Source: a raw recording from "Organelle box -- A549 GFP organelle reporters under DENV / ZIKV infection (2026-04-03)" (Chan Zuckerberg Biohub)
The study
Live A549 human lung adenocarcinoma cells, each well carrying one GFP-tagged organelle marker, were imaged in 3D every 6 h on a spinning-disk confocal under four conditions: two uninfected replicate wells, Dengue virus and Zika virus. The collection allows organelle markers and label-free cell appearance to be compared across conditions. With this marker there are 9 Zika fields (well D3), 9 Dengue fields (C3) and 17 uninfected fields (A3, B3).

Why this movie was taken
It is one field of the Zika well, not chosen for what it shows. Left: GFP-tagged PNPLA2, a marker for lipid droplets. Right: label-free phase of the same field, one plane. There are only 4 frames, at 0, 6, 12 and 18 h after the first; filming began a few hours after virus was added, and the dose is not given. Scale 0.352 µm per pixel. GFP is a maximum projection that may not span the whole cell depth, shown at gamma 0.7 with fixed contrast; bright parts can saturate. No channel reports which cells are infected. Bleaching, drift and focus are uncorrected, and cells can move, divide or detach unseen between frames. Fields of one well may overlap and are not independent replicates.

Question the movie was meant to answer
In a Zika-exposed well, do the PNPLA2 signal and the cells' number, shape and phase texture change over 18 h, and if so how?

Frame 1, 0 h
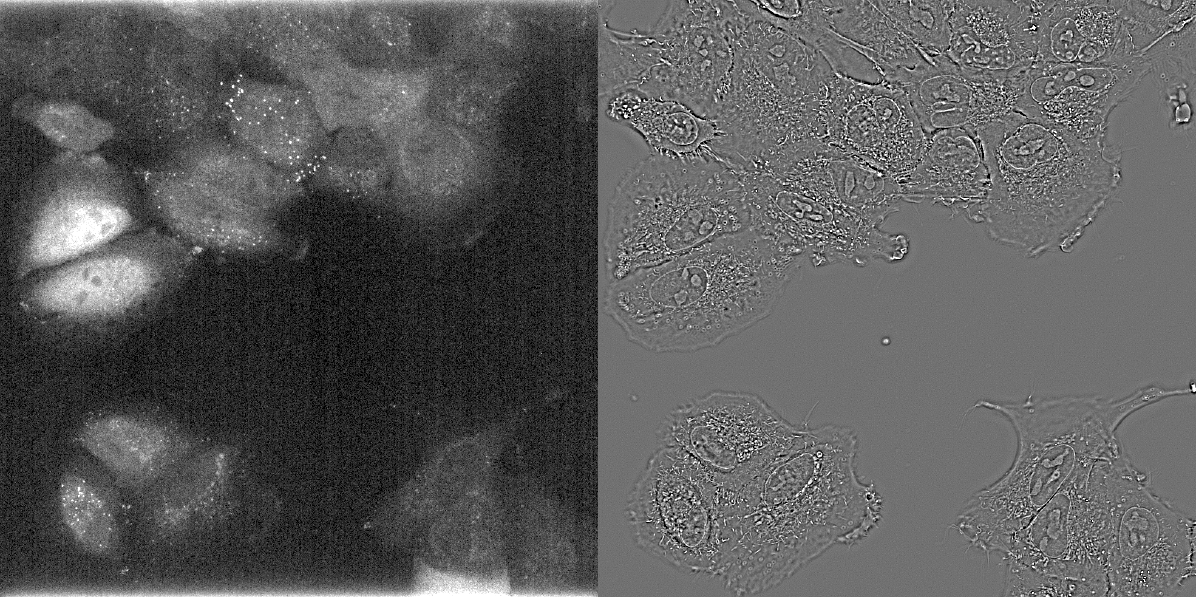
A549 cells store surplus fatty acids as triglyceride in lipid droplets, which bud from the ER. PNPLA2 (adipose triglyceride lipase, ATGL) docks on droplets and cuts the first fatty acid from triglyceride, supplying fuel and membrane precursors. The GFP tag reports where the lipase sits: puncta probably mark lipase-coated droplets, while haze is undocked protein, so neither directly measures stored fat or lipase activity. Flaviviruses replicate on remodelled ER, and in other work their capsid binds droplets and infection alters droplet stores, in directions that vary with cell type. The experiment asks whether Zika exposure shifts this balance or harms the cells.

At this point the cells look healthy. They form well-spread islands around open substrate, with broad thin lamellae, clear nuclei and nucleoli, and granular perinuclear cytoplasm, without widespread rounding or large vacuoles. PNPLA2 already varies greatly between neighbours. Two adjacent cells carry strong diffuse signal over nucleus and cytoplasm, with gaps matching nucleoli, probably because expression exceeds available droplet surface. Others are dim but hold discrete puncta, some clustered near cell borders. This variation probably reflects differing expression and droplet load, and cannot identify infected cells. Virus was added hours earlier, so this is not a true pre-infection baseline.

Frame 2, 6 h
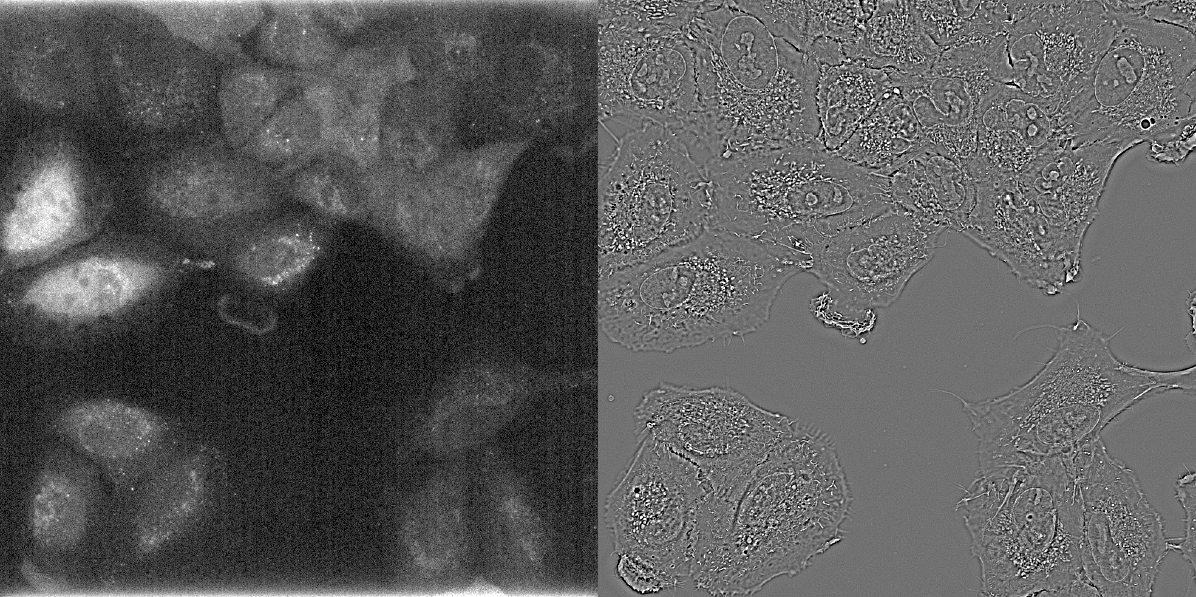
The cells spend this interval migrating, spreading and probably dividing rather than degenerating. They advance over the bare substrate, which shrinks from about 40% to 28% of the field. A tapered cell from the lower island reaches toward the upper one, and one border cell pushes a curled membrane ruffle into the gap. PNPLA2 outlines that ruffle as a thin, droplet-free band, probably undocked lipase in folded, thicker cytoplasm. Where one upper-island cell carried the most conspicuous peripheral puncta, two cells now face each other across a straight border, so it has probably divided.

Lipase distribution shifts cell by cell. The lower of the two strong expressers remains largely diffuse but now shows a brighter perinuclear crescent with a few puncta, which could reflect lipase docking on droplets there or recruitment to nearby ER. A dimmer cell at the free edge carries an arc of puncta around its nucleus, well inside a broad lamella. The old peripheral puncta have mostly gone, and bright puncta fall across the field by nearly half. Uninfected fields also lose bright puncta over the same six hours, so droplet turnover, focal depth or imaging conditions common to the wells explain the fall better than Zika does.

Nuclei, nucleoli and granular cytoplasm persist, without widespread rounding or obvious loss, so no clear Zika damage is visible yet.

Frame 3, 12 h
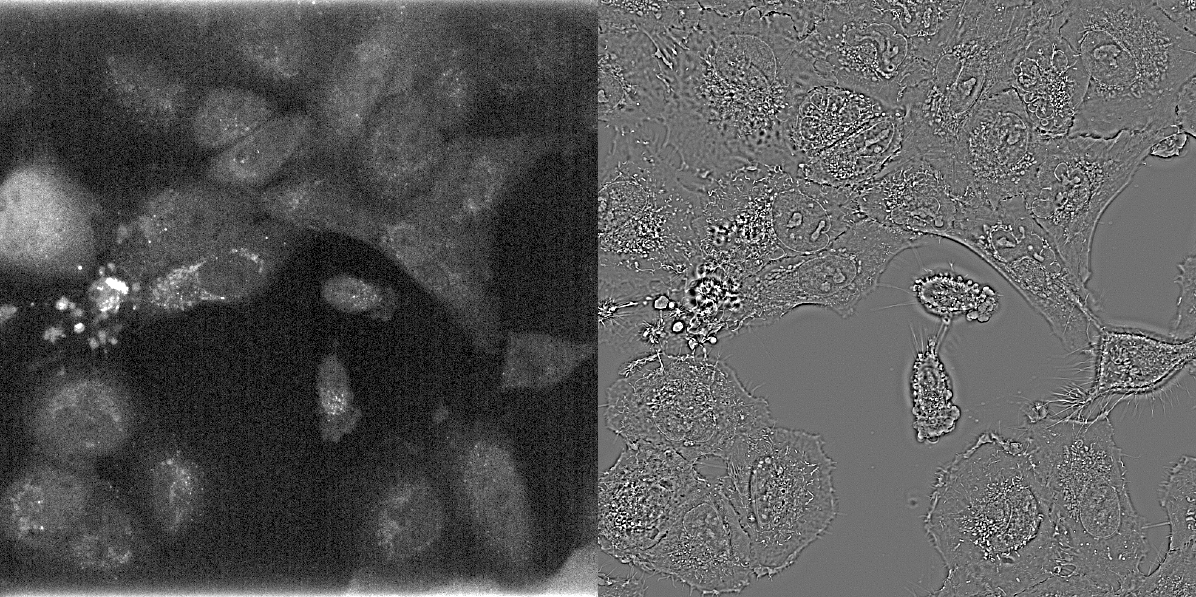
One cell has probably died by apoptosis while the others keep closing the gap. Where the lower strong expresser lay, there is now a cluster of refractile rounded bodies rich in PNPLA2, as expected if it shrank and broke into membrane-bound fragments. Their brightness probably reflects lipase packed into condensed cytoplasm rather than new droplets. Three uninfected fields show no comparable refractile debris at this time, while another Zika field does, which makes a Zika effect more plausible. Lipase overexpression, ordinary culture death and migration out of view are not excluded, and all the Zika fields come from one well.

In the gap, two small compact cells lie end to end, joined by thin threads and with blebs at their outer ends. They are probably daughters respreading after division, as a similar compact pair occurs in an uninfected field, though two retracting cells could look alike. The closely apposed pair in the upper island was already present at 6 h, so its division was earlier. Across the gap, a thick triangular cell has pulled in and left a fan of retraction fibres, a shape that uninfected cells also adopt.

Beside the debris, a spread cell carries dense PNPLA2 puncta crowded against one side of its nucleus. If it is the free-edge cell of 6 h, its lipase-coated droplets were perinuclear then too and have gathered toward one pole. Most other cells remain spread with intact nuclei, although granular cytoplasm looks coarser in many.

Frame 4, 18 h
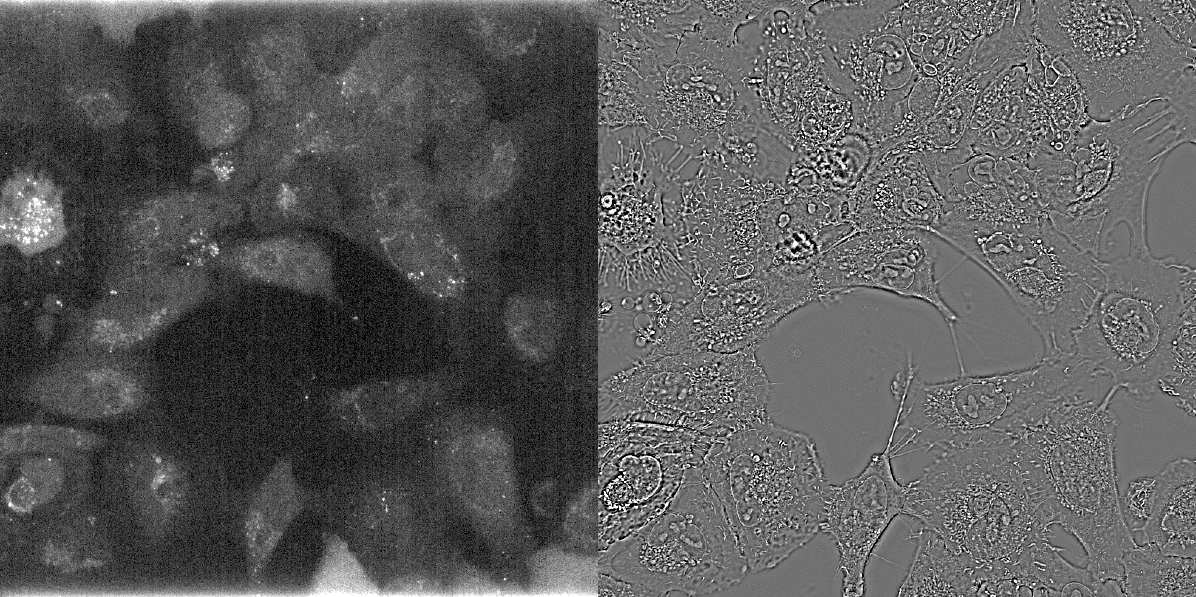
The second strong expresser has changed sharply. It has contracted, its lipase-bright area falling from about 610 to 360 µm² (both cut by the field edge), and spiky retraction fibres surround a dense, granular body. Its PNPLA2, diffuse at 12 h, now includes many coarse puncta. Lipase may have docked on new or enlarged droplets, but stressed cytoplasm, aggregates or lysosomes could look similar. Both strong expressers have now deteriorated, yet strong expressers in two uninfected fields stay spread and mostly diffuse through 18 h. Overexpression alone therefore explains this poorly; Zika, perhaps combined with high expression, is plausible but untested.

Most of the apoptotic debris has left its earlier place, where a few pale vesicles with little PNPLA2 remain. Two refractile clusters holding PNPLA2 puncta now lie against cells of the upper island, perhaps fragments that drifted or were engulfed by neighbours, or remains of new deaths.

The two compact cells are no longer in the gap, and spread cells with long thin processes line its edges. This favours respreading daughters, though their identity is uncertain. At the lower left, PNPLA2 rings a granular body about 12 µm across that indents a nucleus. It could be a vacuole, an engulfed body, or ER gathered beside the nucleus, as Zika replication compartments do in other cells (PMC10754076).

Most cells remain attached with recognisable nuclei, but coarse phase texture now covers about 18% of cell area, against 6% at 0 h. Two other Zika fields coarsen alike (18–21%), while three uninfected fields reach only 3–11%. This points to a change in the Zika well beyond a few dying cells, though focus and well differences could contribute.

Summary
A549 cells store fatty acids as triglyceride in lipid droplets, and PNPLA2 releases them by docking on the droplet surface. GFP shows where the lipase sits, not stored fat or lipase activity. At 0 h, healthy spread islands surrounded open substrate; two neighbours carried strong diffuse PNPLA2, while dimmer cells held scattered puncta. By 6 h cells had migrated and ruffled, one punctate cell had probably divided, bright puncta were fewer, and the lower strong expresser had gained a perinuclear crescent. At 12 h refractile, PNPLA2-rich bodies lay in its place, probably apoptotic remains, while a compact pair in the gap suggested recent division. By 18 h the other strong expresser had contracted onto retraction fibres, with coarse puncta added to its diffuse signal. Refractile clusters lay against upper-island cells, and one lower-left cell held a PNPLA2-ringed body. Meanwhile spreading, migration and probable division narrowed the open substrate from about 40% to 14%. The population kept growing and rearranging while a few cells failed and cytoplasmic texture coarsened more widely.

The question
Partly. PNPLA2 changes cell by cell. Median signal over the cells changes little, and bright puncta are fewer at 18 h than at 0 h in all three uninfected fields too, so that fall is not specific to Zika. Nuclei rise from roughly 23 to 32 by eye, with crowded edges uncertain, and gaps narrow in uninfected fields as well, so growth does not separate the conditions. Texture and cell damage do differ. Coarse phase texture rises from 6–8% to 18–21% of cell area in three Zika fields, but is 3–11% at 18 h in three uninfected ones. Strongly refractile patches, which include debris, contracted cells and some rounded cells, number 6, 16 and 11 in the Zika fields at 18 h, against none or one in each uninfected field. This fits early Zika damage but does not prove it: the Zika fields share one well, focus may differ, and there is no infection reporter or pre-infection baseline. The intact majority does not show resistance, because infection may be delayed or sparse.

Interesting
1. PNPLA2 became punctate in both strong expressers around their decline: a few puncta at 6 h before one was lost, and many at 18 h as the other contracted. Strong expressers in two uninfected fields stayed spread and mostly diffuse, so expression alone is a poor explanation. It could be stress-induced droplet formation, aggregation or lysosomal capture; the change is clear, its cause unknown. Image every 10 minutes with neutral-lipid, lysosome and death dyes, and compare expression-matched uninfected cells and catalytically dead PNPLA2.

2. PNPLA2 rings a granular body about 12 µm across that indents the nucleus of a lower-left cell at 18 h. It might be a vacuole, engulfed debris, or ER and droplets gathered around a perinuclear replication compartment, which covers 50–300 µm² in other Zika-infected cells (PMC10754076); low confidence. Neutral-lipid, ER, LAMP1 and membrane labels in 3D, with staining for viral double-stranded RNA, would separate these.

3. Coarsening and refractile patches appear across all three Zika fields by 18 h and much less in uninfected ones. This may be an early cytopathic effect, visible without labels before the layer breaks up; moderate confidence for a well difference, low for its cause. Replicate wells fixed at 18 h and stained for viral antigen and cleaved caspase-3 would show whether coarse cells are the infected ones.

